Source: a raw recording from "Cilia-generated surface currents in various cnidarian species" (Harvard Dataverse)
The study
A survey of water movement along the body surface of live cnidarians, including corals, anemones, corallimorpharians, zoanthids, octocorals, hydrozoans, scyphozoans, cubozoans and a staurozoan, and of whether cilia drive it. Usually three specimens or colonies per species were filmed; no treatments or controls are recorded.

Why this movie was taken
It is one of three recordings of this species, a sea pen octocoral with polyp-bearing leaves. A concentrated suspension of fluorescent beads (63-75 µm per the archive) was applied as tracer; when is not recorded. Beads are pink, red or orange dots, and glow makes them look larger than they are. Cilia are not labelled. This is a single-view magnified colour video, apparently in white light although the archive lists red fluorescence. Frames are 0.1001 s apart, from 0.0 to 32.6 s of a 33 s video, assuming real-time playback; one frame in 3 was kept and the image shrunk 4.5 times. Scale and the animal's orientation are unknown. Beads can also move by sinking, leftover flow from application or the animal's own movements, and can stick in mucus; whole-view shifts and focus or brightness changes can come from the camera or operator.

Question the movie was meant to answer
Do beads move along the surface of this sea pen, and if so where, in which direction and how steadily?

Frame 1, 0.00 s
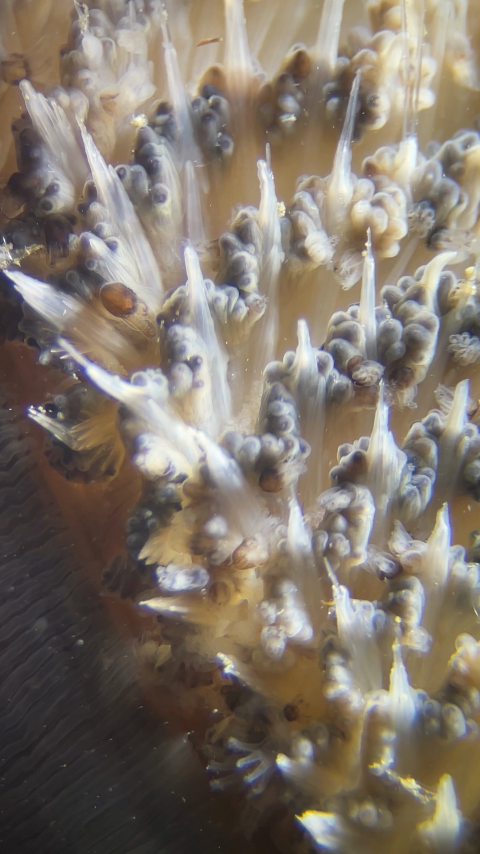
This is part of a living sea pen colony, whose leaves carry many small feeding polyps (autozooids). The translucent spikes are probably bundles of needle-like calcareous sclerites, which in *Pteroeides* form rays that stiffen the leaf and project as spines at its margin. The clusters of grey and brown knobs between them are probably contracted autozooids with their tentacles folded in. The dark, finely wrinkled sheet beside the leaves may be contracted body wall, but I can't identify it with certainty.

In other sea pens, polyps share gastrovascular canals, and specialised siphonozooids pump water to inflate the colony. Octocoral tentacles capture particles, while cilia and mucus can move material over the epithelium. The beads test whether water moves along this surface, and where, in which direction and how steadily. Cilia are unlabelled, so bead motion alone would not prove ciliary transport.

At the start, the colony is largely but not wholly withdrawn. Most knobs are rounded and compact, yet one polyp beside the dark sheet spreads blunt, finger-like tentacles, and several polyps hanging from the clusters deeper in the leaf array show translucent, feathery tentacles, drooping or in rosettes. These partly expanded polyps are where feeding or withdrawal could be seen. Scattered pale specks over the wrinkled surface and yellowish clumps on some spine tips could be beads, debris or mucus-bound material. A single frame cannot show whether anything is flowing.

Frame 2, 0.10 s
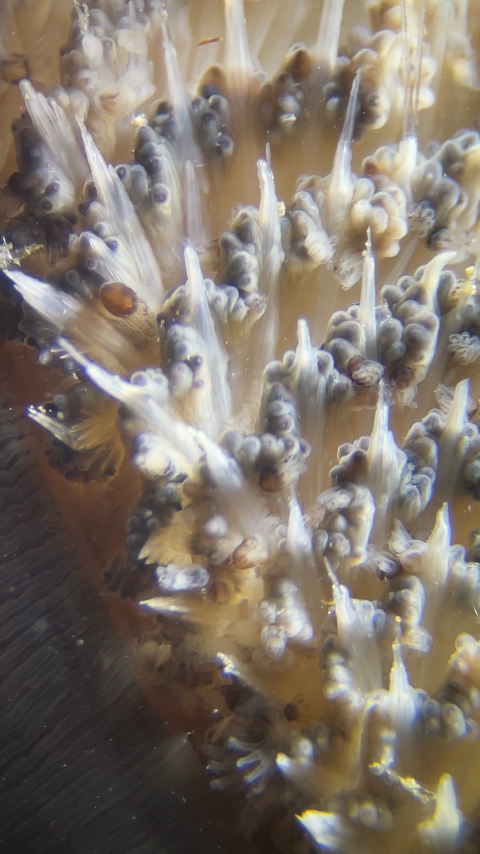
The colony holds its posture over this tenth of a second: the knobby polyps stay compact, the blunt tentacles beside the dark sheet stay spread, and the sclerite spines keep their positions relative to one another. No polyp visibly twitches or withdraws, although an interval this short would miss the slower swelling and deflation by which sea pens change shape.

The bright specks and the yellowish clumps at the spine tips also keep their places relative to the tissue, so no surface transport can be read yet. That does not argue against a current. A slow, cilia-driven flow of some tenths of a millimetre per second would carry a bead of this size less than about one diameter in this time. The clumps are probably stuck to the spines, perhaps in mucus, and would then be poor tracers even if water were moving past them.

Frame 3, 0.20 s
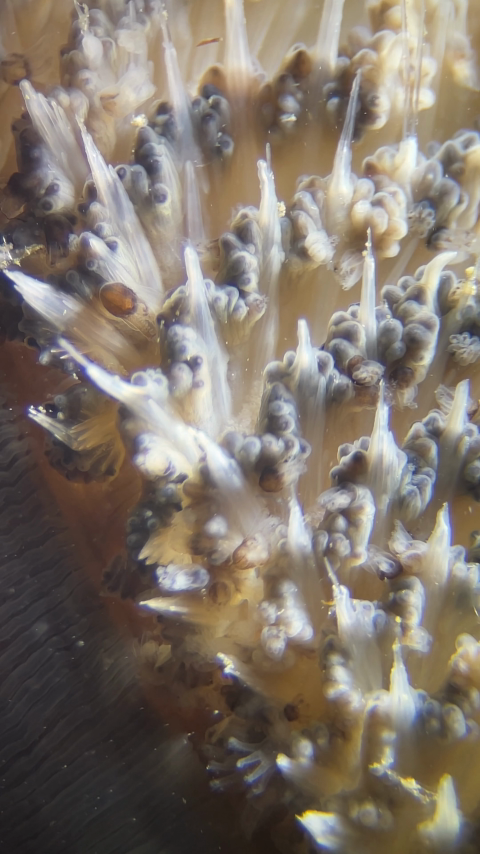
The colony still holds its posture. The partly open polyp beside the dark sheet keeps its tentacles spread without a flick or inward curl, and the neighbouring polyps neither open nor withdraw further. Holding still fits a colony at muscular and hydrostatic rest over this short span, though slow inflation through the shared canals would not show in 0.2 s.

The yellowish clumps on the spine tips, and the small specks around the spines and polyps, also keep their positions relative to the tissue, so there is still no readable surface transport. The clumps have now stayed put through three frames, which weakly supports their being stuck, probably in mucus or snagged on projecting sclerites. The loose-looking specks remain the better candidates for revealing a current, but slow drift would need a longer interval to show.

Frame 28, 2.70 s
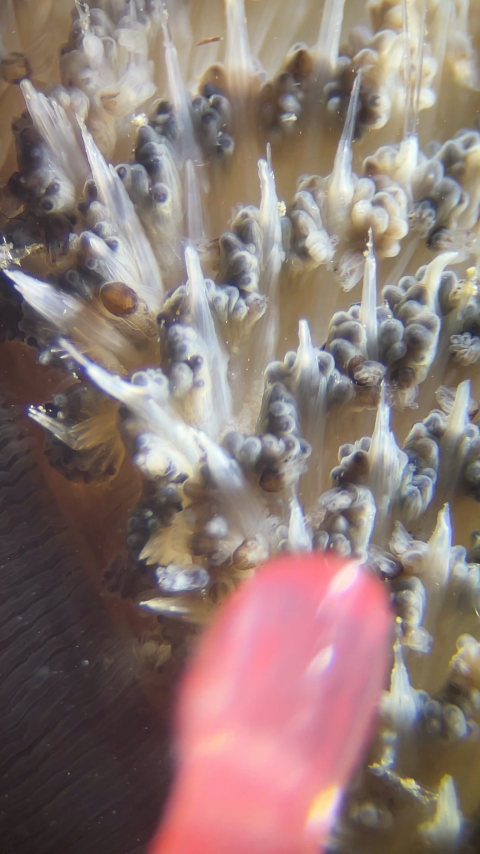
The colony keeps its posture for the first two seconds: the blunt tentacles beside the dark sheet stay spread, the compact polyps neither open nor tighten, and the sclerite spines hold their angles. A pink, rounded tool, probably the pipette carrying the concentrated bead suspension, then arrives between 2.3 and 2.7 s. It is blurred, so it probably hovers above the tissue, and no discrete beads are visible leaving it yet.

Octocoral polyps commonly withdraw when touched, through a nerve net driving their retractor muscles, but the polyps still in view show no such response. The tool hides the spread tentacles, so their reaction cannot be judged.

This timing makes my earlier suggestion that the pale specks and yellowish clumps might be beads less likely; they are more probably debris, mucus or bubbles. The clumps have stayed fixed to the spines. So far there is no convincing surface current, and the first motion after release may reflect the jet rather than cilia.

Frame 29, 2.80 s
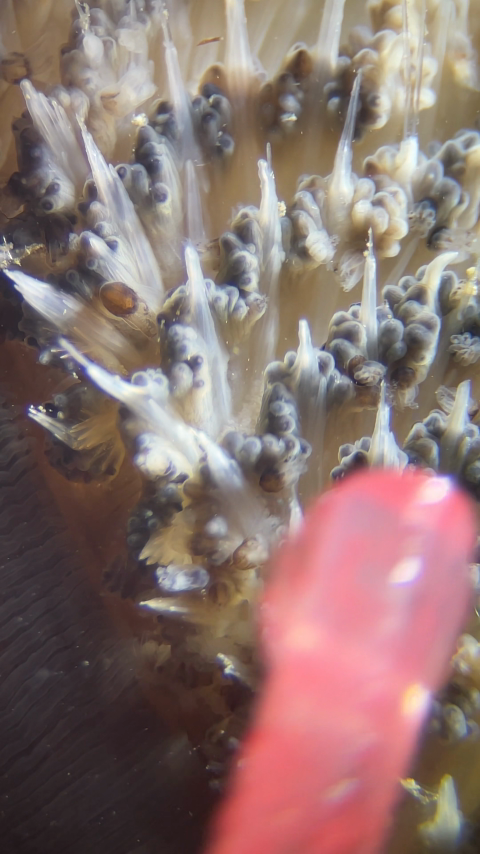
The colony shows no visible reaction as the bead applicator sweeps further over the leaves in 0.1 s. Knobby polyps right beside its leading end keep their shape and spacing, and the nearby sclerite spines are neither bent nor displaced. The tool is strongly blurred and the tissue around it looks undistorted, so it is probably still above the water. If so, the colony has not yet received any mechanical stimulus from it, and its stillness says nothing about how it responds to touch or flow.

The tool's movement uncovers a strip of leaf margin beside the dark sheet, but the tissue there is too dim and blurred to tell whether its polyps are open or withdrawn. No discrete beads appear on the exposed tissue or in the surrounding water, so release is not yet evident. The pink inside the tool fits a dense bead suspension, but surface transport remains untested.

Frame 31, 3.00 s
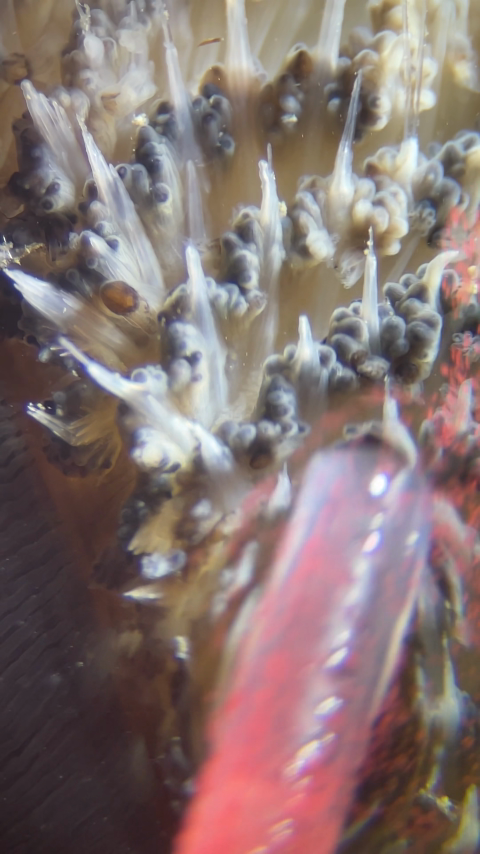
The colony now receives its tracer. The pipette breaks the water surface by 2.9 s, when tissue around it abruptly looks warped, and a dense bead stream is already leaving its tip toward the side of the leaves away from the dark sheet. Within the next 0.1 s the cloud spreads among the polyp clusters and spines there, and beads also lie over the leaf tissue beside the pipette. The cloud's front crosses several polyp widths between frames, far faster than typical ciliary transport, so the ejected jet is probably driving it.

The seemingly curved spines beside the tool are better explained by refraction at the disturbed surface than by bending.

Polyps and spines away from the warped zone keep their shape and position, and no withdrawal is visible in the first 0.1 s or so after release. A ciliary current can be tested only once the jet dies down.

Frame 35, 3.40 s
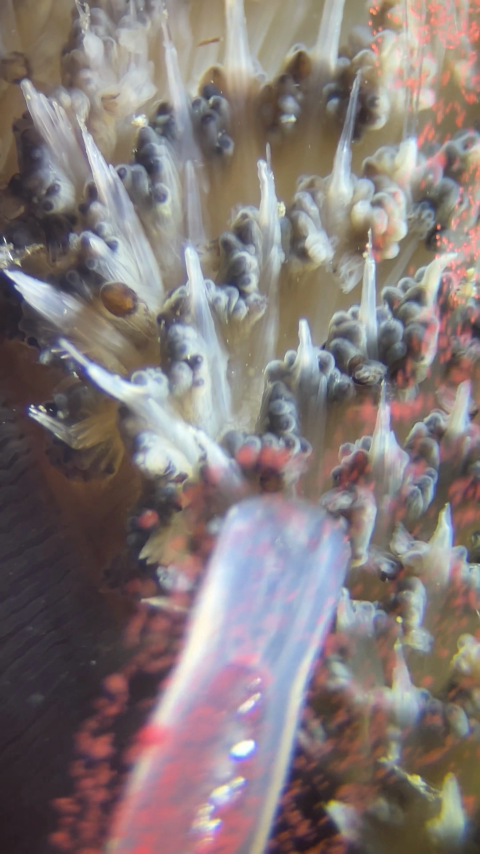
The colony takes the main force of the bead jet without visibly withdrawing. Between 3.1 and 3.2 s a dense stream shoots from the pipette straight across several polyp clusters to the far leaf margins. By 3.3 s it has largely cleared their surfaces, leaving scattered beads mainly on the side away from the dark sheet. The rounded polyps in its path keep their outlines, probably because they were already contracted, and sclerites hold the spines upright. More tellingly, the polyps with feathery tentacles hanging out between the clusters keep them out, so even polyps able to withdraw do not do so at once. A slower response remains possible.

By 3.4 s the pipette has shifted toward the dark sheet, and the spines that looked curved beside it now appear straight, which supports refraction over bending. Blurred beads have also appeared between the leaves and the sheet, probably suspended above the tissue and carried by the tool's wake or recirculating jet water. Such abrupt motion says nothing yet about cilia, and the few beads near polyps may be merely passing over them rather than captured.

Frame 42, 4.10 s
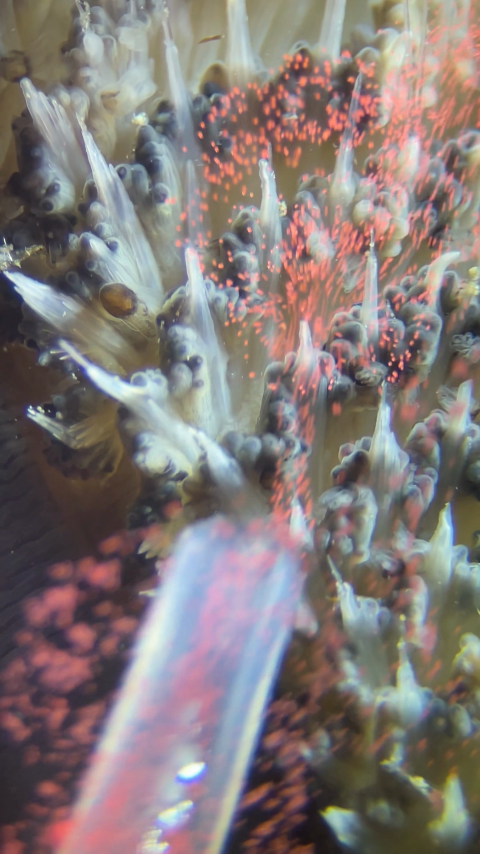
The colony is flooded with tracer by further pulses from the pipette and still shows no visible withdrawal. Fresh bead bursts leave the tip at about 3.6 and 3.8-3.9 s, with a thinner stream at 4.1 s, now aimed between the spines into the middle of the leaf array. Polyp clusters in the path keep their rounded outlines and the spines hold their angles. Along with prior contraction and sclerite stiffening, weak mechanical responsiveness could explain this, but a slow retraction could still follow.

The leading beads cross several polyp rows by 4.0 s, then advance much less by 4.1 s, where many over the far dark polyps look like compact dots rather than streaks. That slowing fits jet momentum dissipating, perhaps aided by drag among the polyps and spines, and does not require cilia. Blurred beads also spread outward over the dark sheet, probably in recirculating water away from the focused tissue. The slowed beads at the far polyps may soon offer a better test of surface transport, if the pulses stop.

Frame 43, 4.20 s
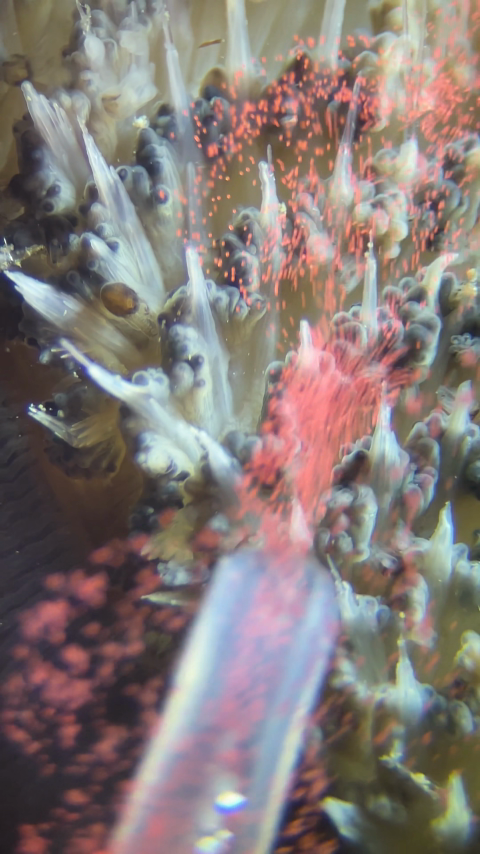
The colony is hit by another pulse before the earlier flow has died away. A dense bead plume leaves the pipette and crosses several polyp clusters in the middle of the leaf array within 0.1 s, again too fast and too closely tied to the tip to be ciliary transport. The polyps beside and beneath its edges stay rounded and the spines within it stay upright, so there is still no visible withdrawal, though the densest part hides the tissue.

Beads over the far dark polyps, ahead of the new plume, shift only slightly, mostly onward along the jet's direction. They are probably coasting on leftover momentum, and the new pulse could soon push them again, which postpones the cleaner test I hoped for there. The blurred beads over the dark sheet also move little, fitting slow recirculation above the tissue. As the pipette backs off, a leaf-margin spine and nearby knobs come into view, with no obvious displacement.

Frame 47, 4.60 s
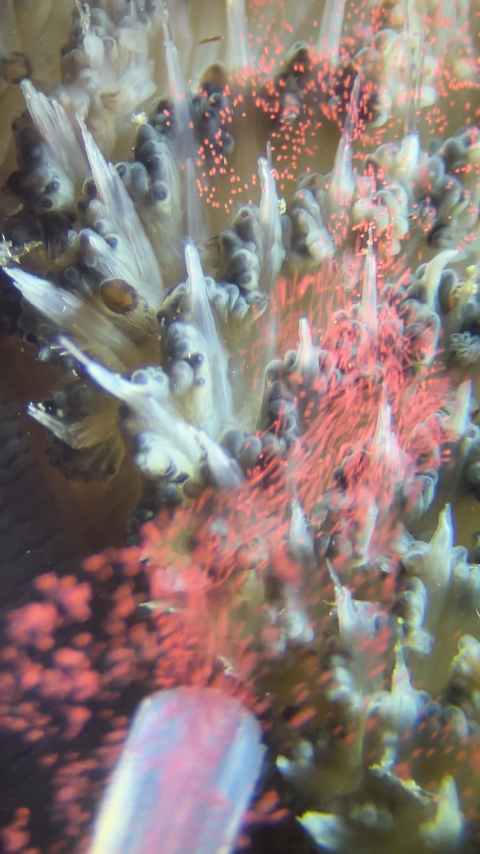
The colony briefly sheds most of one bead pulse and is then hit by another, still without visible withdrawal. By 4.3-4.4 s the dense plume has passed, exposing middle-array polyps as rounded as before and carrying few beads, and polyps that had feathery tentacles out between the clusters still show them where beads don't hide them. Most tracer was therefore flushed past rather than held at once by mucus or tentacles, although most polyps are contracted and expose little capture surface, and the flow may be too fast for beads to settle.

As the pipette backs toward the dark sheet, a new pulse emerges at 4.5 s and by 4.6 s fans as streaks around the spines and over several polyp clusters. Its curved, splayed paths fit a jet spreading and being deflected among stiff leaf margins, with no need for cilia.

At the far dark polyps, the remaining beads are sparser, mostly compact dots. Some linger in the gap beside those polyps, probably in water sheltered from the jet, but I can't distinguish weak ciliary transport from residual circulation there.

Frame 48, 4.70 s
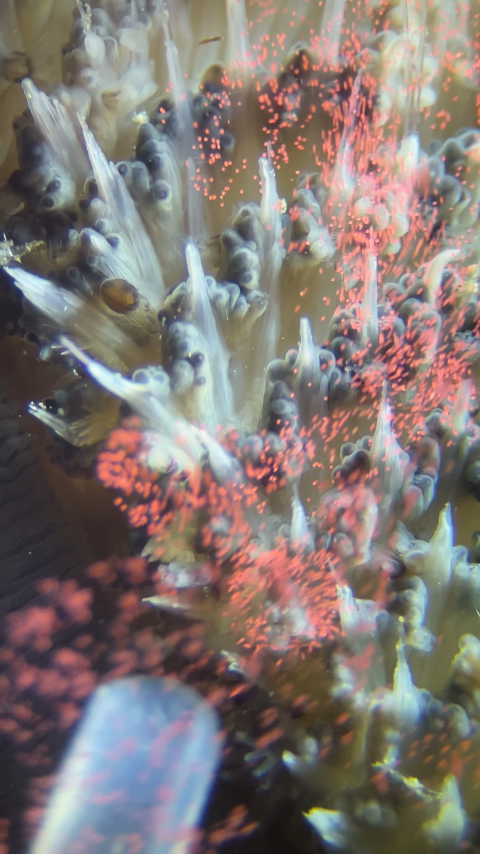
The colony is now in the wake of a pulse that has just ended: the pipette's dense pink core has almost cleared, no stream connects the tip to the tissue, and the tool is backing away over the dark sheet. Beads over the mid-array polyps now appear as shorter streaks or dots, so the flow around them is slowing within about 0.1 s, as expected when jet momentum is lost among the leaves. The cloud has also broken into patches, including one at the leaf margin nearest the dark sheet. Stiff spines and polyp clusters probably divide the flow and shelter pockets of water, with no need for cilia.

Uncovered polyps remain rounded and the spines hold their angles. Pale, finger-like shapes emerging beside the pipette may be the tentacles it had hidden; if so, that polyp hasn't fully withdrawn, but they are too blurred to be sure. Ciliary transport remains untested while beads coast.

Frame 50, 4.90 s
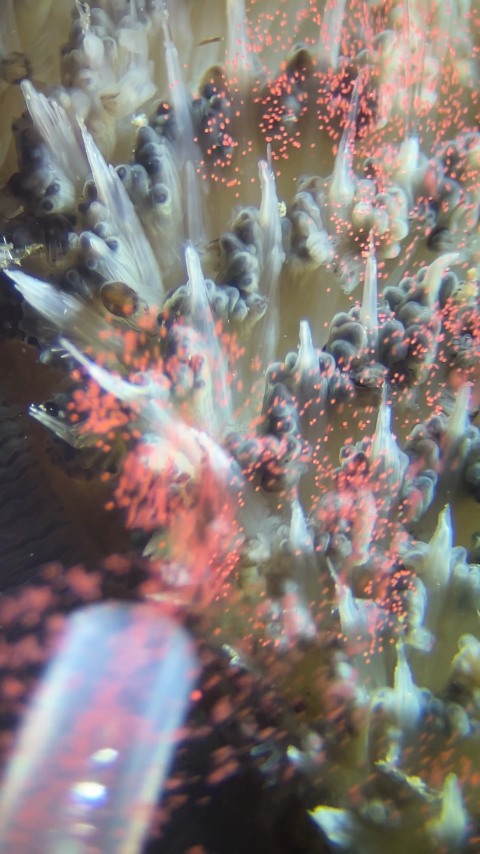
The colony gets only a brief lull before another bead pulse hits, now aimed at the leaf margins beside the dark sheet. Over the mid-array polyps, the streaks from the last pulse shorten to sparse dots by 4.8-4.9 s, and clusters that were veiled in beads re-emerge almost clean. As before, their contracted surfaces hold little tracer in a fast flow.

The bead patch near the dark sheet had already spread outward among the neighbouring spines by 4.8 s, and part of it reaches further between them by 4.9 s. Covering about a polyp cluster's width per tenth of a second, it is probably carried by pipette-driven water, because the tip moves back toward the leaves and a new plume joins it to the tissue at 4.9 s.

Beads around the far dark polyps advance only a little and mostly remain compact, consistent with coasting. No polyp visibly withdraws, and the spines hold their angles, but the renewed pulse again delays any test of ciliary transport.

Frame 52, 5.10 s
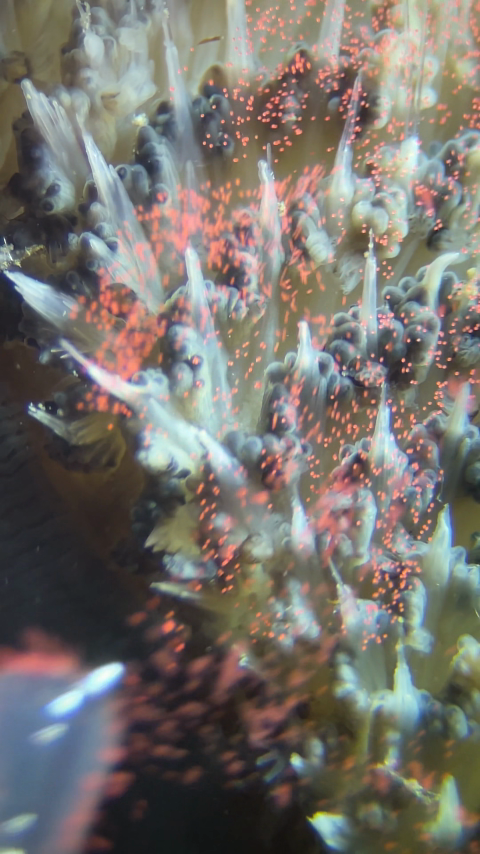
The colony takes the last of this pulse with no visible polyp withdrawal, and the bead supply now appears nearly spent. The pipette looks almost clear by 5.0 s and pulls back over the dark sheet by 5.1 s, with pink left mainly around its rim.

The detached plume fans around the spines at 5.0 s, then passes onto the next polyp clusters by 5.1 s. Its front still covers about a cluster's width per tenth of a second, but its streaks shorten, so this is still jet water losing momentum among stiff leaf margins. The margins beside the sheet re-emerge almost bead-free, with their knobs still rounded, so the contracted surface again holds little tracer.

Blurred beads beside the retreating tool shift and streak, probably in its wake. Beads at the far dark polyps barely advance. If no further pulse follows, those should give the first fair test of surface transport.

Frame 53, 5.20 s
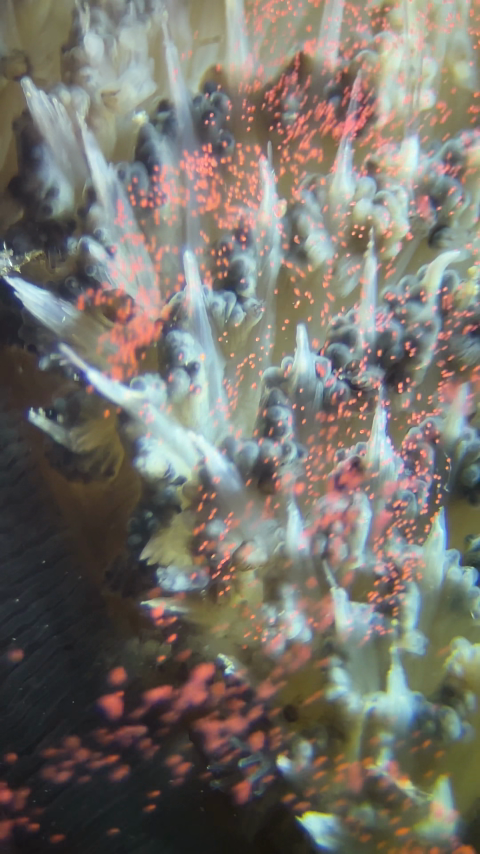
The colony is now free of the applicator, which leaves the view between 5.1 and 5.2 s, so from here any bead motion is leftover flow, sinking or the animal's own transport unless the tool returns. Momentum still dominates: the bead patch among the spines on the far side of the leaves moves on by roughly a polyp cluster's width in 0.1 s, while the patch lodged at the leaf margin beside the dark sheet advances much less. Water is probably being slowed and sheltered between the stiff sclerite rays there, which would produce this difference without cilia.

Over the dark sheet, uncovered again with its fine wrinkles unchanged, large blurred beads hang above the tissue, probably stirred by the tool's withdrawal. Blunt, finger-like tentacles are again visible at the sheet's edge, partly behind beads, and polyps deeper among the leaves also still show feathery tentacles. Expanded polyps have thus ridden out the pulses without fully withdrawing; most others remain rounded.

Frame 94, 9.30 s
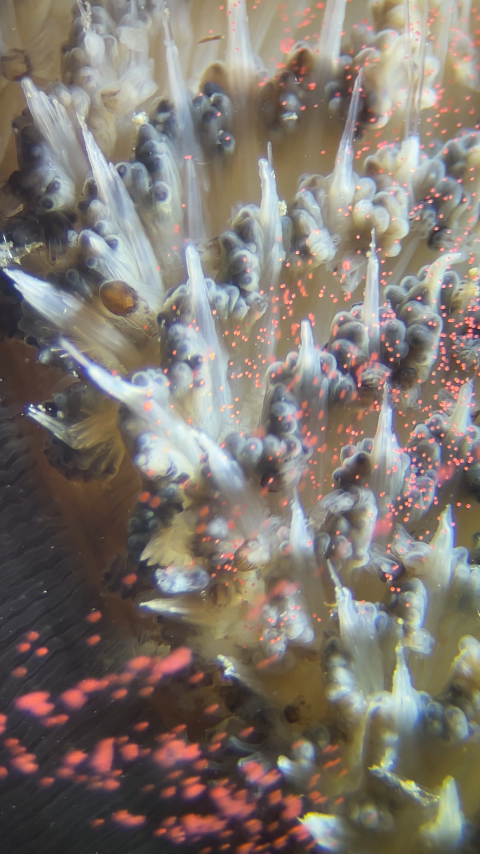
With the applicator gone, the colony sits in slowly decaying jet water. Residual flow carries the dense patches off the leaf margin and most of the tracer off the far dark polyps by about 6.6 s, again uncovering the brown, rounded structure at the margin, which I can't identify.

Over the dark sheet, blurred beads travel together away from the leaves, while specks on the sheet stay fixed. They lose roughly half their speed by 9.3 s, and beads nearer the upper leaf margins move several times slower. This shear and decay fit water recirculating above the tissue.

Over the middle leaves, away from the sheet, many compact beads stream together across the polyp clusters in the direction the jet had pointed, covering roughly half a polyp width per second at 6.6 s and about half that by 8.6 s. A stream that keeps the jet's heading and fades is best explained by leftover momentum, though a weak ciliary contribution is possible. Beside it, other beads barely move from about 7 s, probably settled, stuck or sheltered.

The polyps neither withdraw nor open. Some beads now rest on the expanded tentacles of one polyp, and two drift slowly up to a dark, tentacled one beside it.

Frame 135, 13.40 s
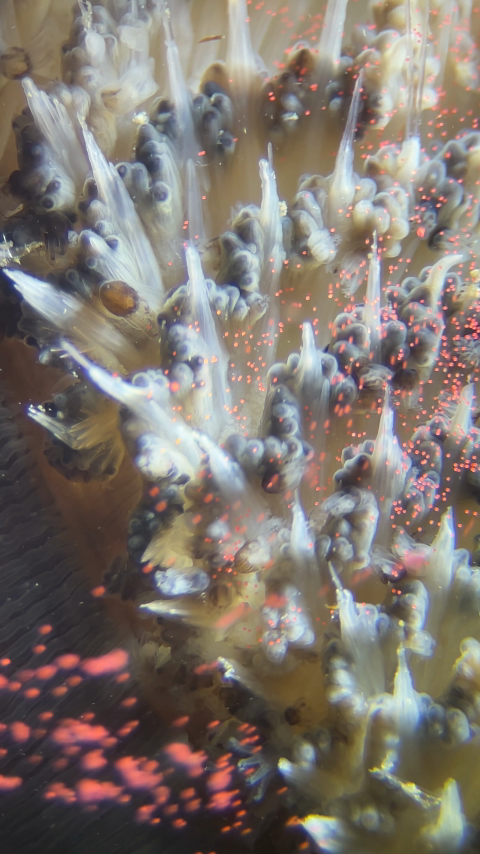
The water over the colony is being reorganised rather than simply stopping. Over the dark sheet, blurred beads drift together away from the leaves while specks on the sheet stay put, and they keep losing speed through 13.4 s: the fastest clumps drop by more than half, while an isolated bead near the upper margin has already settled to a slow, steady pace. Beads nearest that margin move slowest and bend gradually to run along it.

Over the middle leaves the stream changes course. At about 10 s beads there still move partly onward along the jet's line, but by 11-13 s many cross the polyp clusters away from the sheet, about twice as fast as just before. Most of these are more blurred than beads at rest, so they probably ride above the epithelium. Water thus spreads from the leaf border in opposite directions over sheet and leaves. A turning circulation could do this; ciliary tracts fixed in the epithelium should not change heading within seconds.

Beads pass the spread tentacles at the sheet's edge without clear capture. Among the leaves, many compact beads stay with the tissue, and two have come to rest together on the dark, tentacled polyp. No polyp withdraws.

